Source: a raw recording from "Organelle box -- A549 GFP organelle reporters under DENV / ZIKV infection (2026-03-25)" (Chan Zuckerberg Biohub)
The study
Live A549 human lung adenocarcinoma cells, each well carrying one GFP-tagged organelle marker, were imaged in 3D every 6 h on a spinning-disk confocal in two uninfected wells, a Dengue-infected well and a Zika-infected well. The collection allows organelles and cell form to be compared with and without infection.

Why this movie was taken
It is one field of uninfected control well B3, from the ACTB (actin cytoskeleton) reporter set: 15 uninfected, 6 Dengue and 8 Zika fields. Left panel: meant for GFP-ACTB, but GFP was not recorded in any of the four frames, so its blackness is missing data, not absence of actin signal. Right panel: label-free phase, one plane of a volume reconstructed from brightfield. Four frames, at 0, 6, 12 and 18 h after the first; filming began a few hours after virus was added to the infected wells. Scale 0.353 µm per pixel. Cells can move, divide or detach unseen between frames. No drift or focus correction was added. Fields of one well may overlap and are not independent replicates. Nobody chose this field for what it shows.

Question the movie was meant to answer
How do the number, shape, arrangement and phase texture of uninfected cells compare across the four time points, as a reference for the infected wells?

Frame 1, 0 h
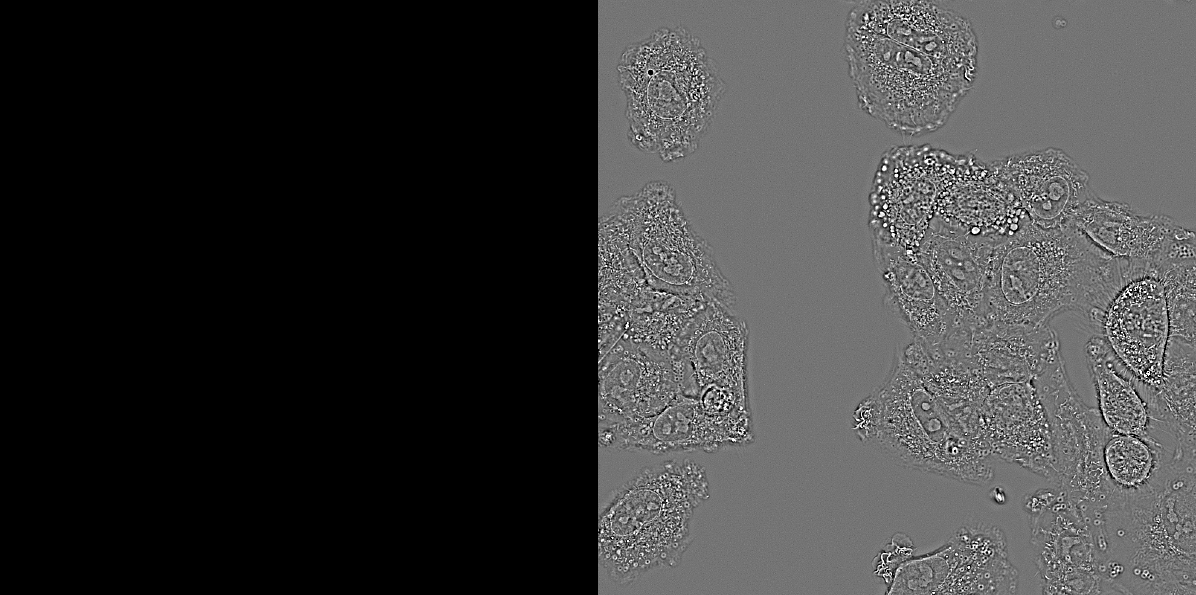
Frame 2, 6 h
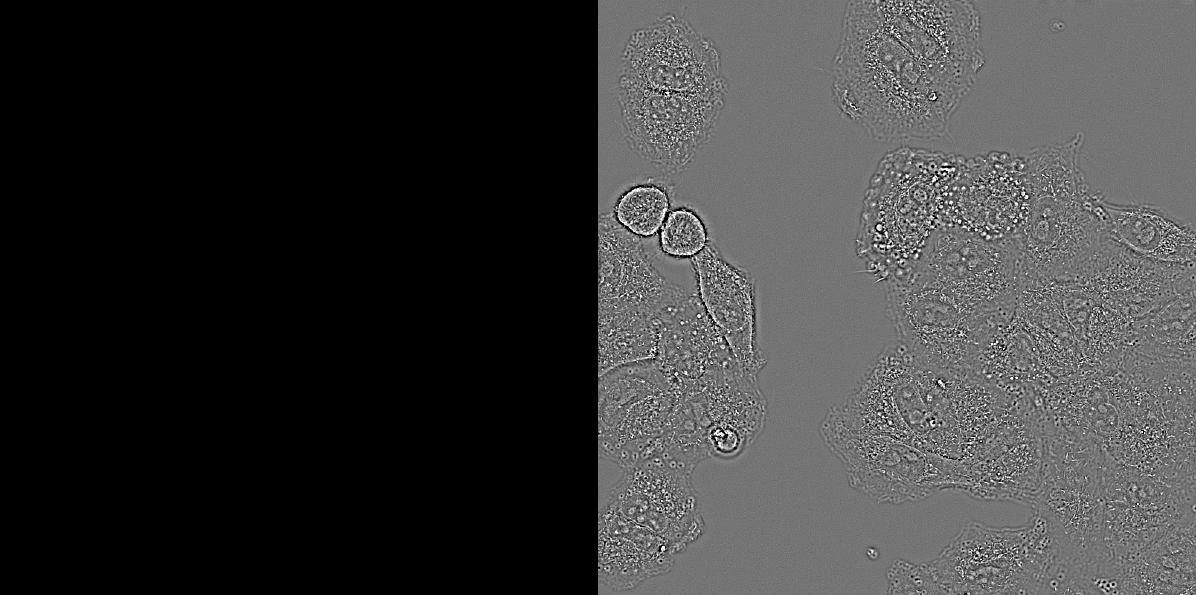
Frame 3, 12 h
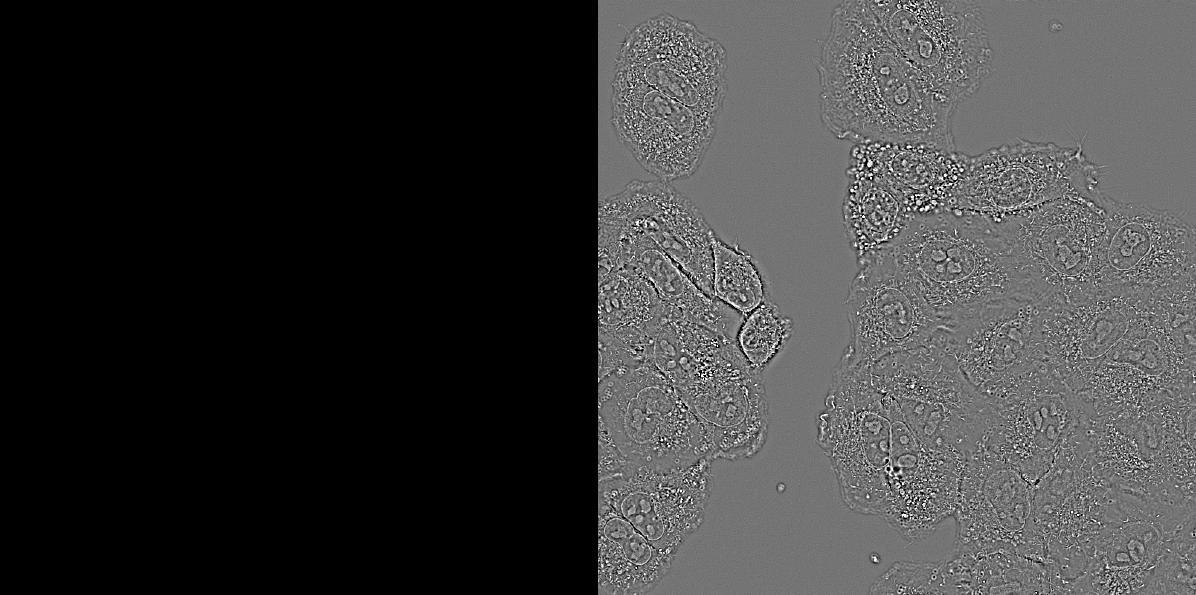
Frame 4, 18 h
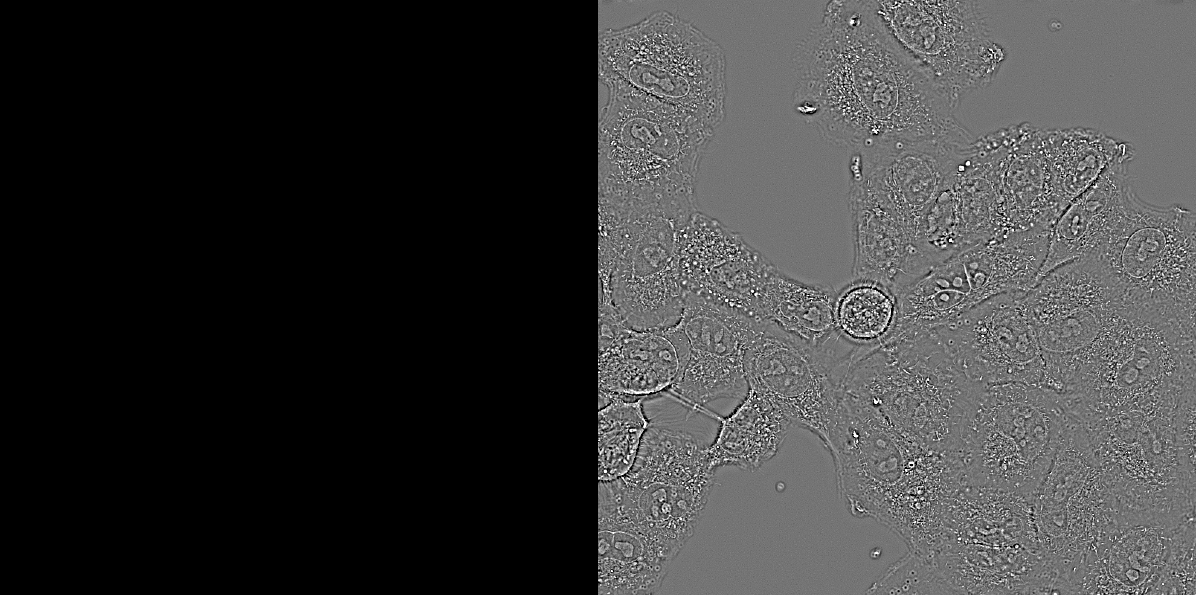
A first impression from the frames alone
Straight, knobbed thread about 18 µm long joins two separated cells, at least one with an interphase-type nucleus. The thread is straight as if under tension, has a knob with a short side projection near its midpoint, and in close-up has two parallel edges. A cytokinetic bridge with midbody is likeliest. The compact cell at one end already has a large, smooth nucleus with nucleoli, so if this is a bridge, abscission is late relative to nuclear reassembly, and the sisters have been pulled apart first. In HeLa cells, pulling on the bridge is known to delay abscission. A membrane nanotube or retraction tether could look the same.

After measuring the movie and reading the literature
Long straight thread with midpoint knob joins cells
In one field of uninfected lung cancer cells, a straight thread about 23 µm long with a knob near its middle joins two cells, and most likely it is the ordinary last link between two cells that have just divided, although no marker was there to prove it.

When an animal cell divides, the two daughters stay joined for a time by a thin bridge with a dense knob, the midbody, at its centre. One thread in this uninfected A549 field has that form. Proof would need a midbody or tubulin label, the division itself on film, or the thread's height, and this record offers none of them.

What is seen. In the last frame (18 h) a thread joins two compact cells across a gap in the left island; it is not there in the three earlier frames. It is 22.8 µm long, rather than the 18 µm first reported, and strays from a straight line by at most 0.34 µm. A small knob sits 46-48% of the way along, with a short side projection. The two parallel edges are present on most of the thread but converge towards the right cell. A tilted thread passing through focus could produce that in a single reconstructed plane, so they should not be read as its walls. The gap is partly filled by thin lamella.

What went against it. Contrast alone does not identify a thread: five of 10,383 random segments matched it, and all five were cell edges. The knob is clear beside its neighbours but weak against the whole thread (1.7 robust SD), and other strands also have bright points. None of five other movies holds an exact match. One uninfected field has a straight 28 µm thread brightest near one end, and two infected fields have weaker strands. One movie is mostly out of focus.

What is inferred. A cytokinetic bridge is the best reading, at about 75%. Published HeLa bridges are 5-30 µm long with midbody rings of 1.0-1.2 µm, and an A549 example is described as similar. Compact touching pairs suggest that cells here are dividing. A nanotube is the main rival; a retraction fibre is less likely. Sisterhood is not shown.

The first reader also proposed that abscission is late because a nucleus already looks like interphase. That does not follow: nuclei normally reform before the bridge is cut (established knowledge), and a nuclear outline is visible at both ends, less surely on the right. That straight bridges are cut later is a reported HeLa result, but one frame measures neither age nor tension.

The dataset has no paper, and a search found none. Only a live, label-free picture of one probable example is left as new, so interest is low.

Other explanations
1. Tunnelling nanotube between non-sisters, about 13%. For: A549 forms tubulin-containing nanotubes (PMC6180646), lengths overlap, and cargo makes bulges (PMC6997949). Against: the knob lies almost at the midpoint and both end cells are compact. One still frame cannot exclude a passing bulge.
2. Retraction fibre or tether left as two touching cells separated, about 8%. For: fine straight fibres surround a rounded cell in uninfected1_2 frame 2. Against: the 1 fibre measured is a thin single line with low contrast (short-window peak 29 against 48).
3. Edge or fold of the underlying lamella, or a reconstruction artefact, about 4%. For: cell edges give equal contrast scores, and lamella lies beneath. Against: the thread runs cell to cell, crosses the lamella edge and has a discrete knob.
4. Chromatin in a true bridge, with a checkpoint delay: a subcase of the best explanation, untestable without a DNA label.

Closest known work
NEAREST: PMC8781846, opened at passages: SEM of HeLa mitotic bridges 5-30 µm long, 250-760 nm wide, midbody rings 1.0-1.2 µm; the text says an A549 bridge and midbody (Supplemental Figure S4, not viewed) look similar. Same: cell line, length, knob. Differs: nanoparticle-treated cells, SEM and tubulin. Left as new: only a live label-free view of one probable example.
PMC9730121, opened at passages: review reporting from Lafaurie-Janvore 2013 that straight, likely tensed HeLa bridges show delayed abscission, and that the farther sisters can move apart, the later it is. Same: straight bridge, separated cells. Differs: HeLa, measured forces and timing. The 2013 paper itself was not found in the search and not opened.
PMC6180646, opened at passages: tubulin-stained nanotubes in A549 and other lines; the main rival.
PMC6997949, opened at passages: review on telling nanotubes, cytonemes and intercellular bridges apart.
PMC10908825, opened at passages: times HeLa abscission by phase contrast, frames every 10 min, so bridges are followed without labels.
PMC2893098 and PMC8699595, opened at passages: background on abscission timing and the checkpoint.

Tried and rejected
Tracking the two end cells back to 12 h: rejected, because the island rearranges and several cells could be the parent. Diameter from the paired lines: rejected, as the spacing changes along the thread and may be a focus fringe; no in-focus reference of known width was available. Random-segment contrast as proof of a thread: rejected after checking the five hits, all cell edges. Knob peak as a specific sign: rejected, since every comparison strand has a peak. An automatic two-line template fit was unstable on the right arm. Infected versus uninfected comparison: not attempted, too few examples.

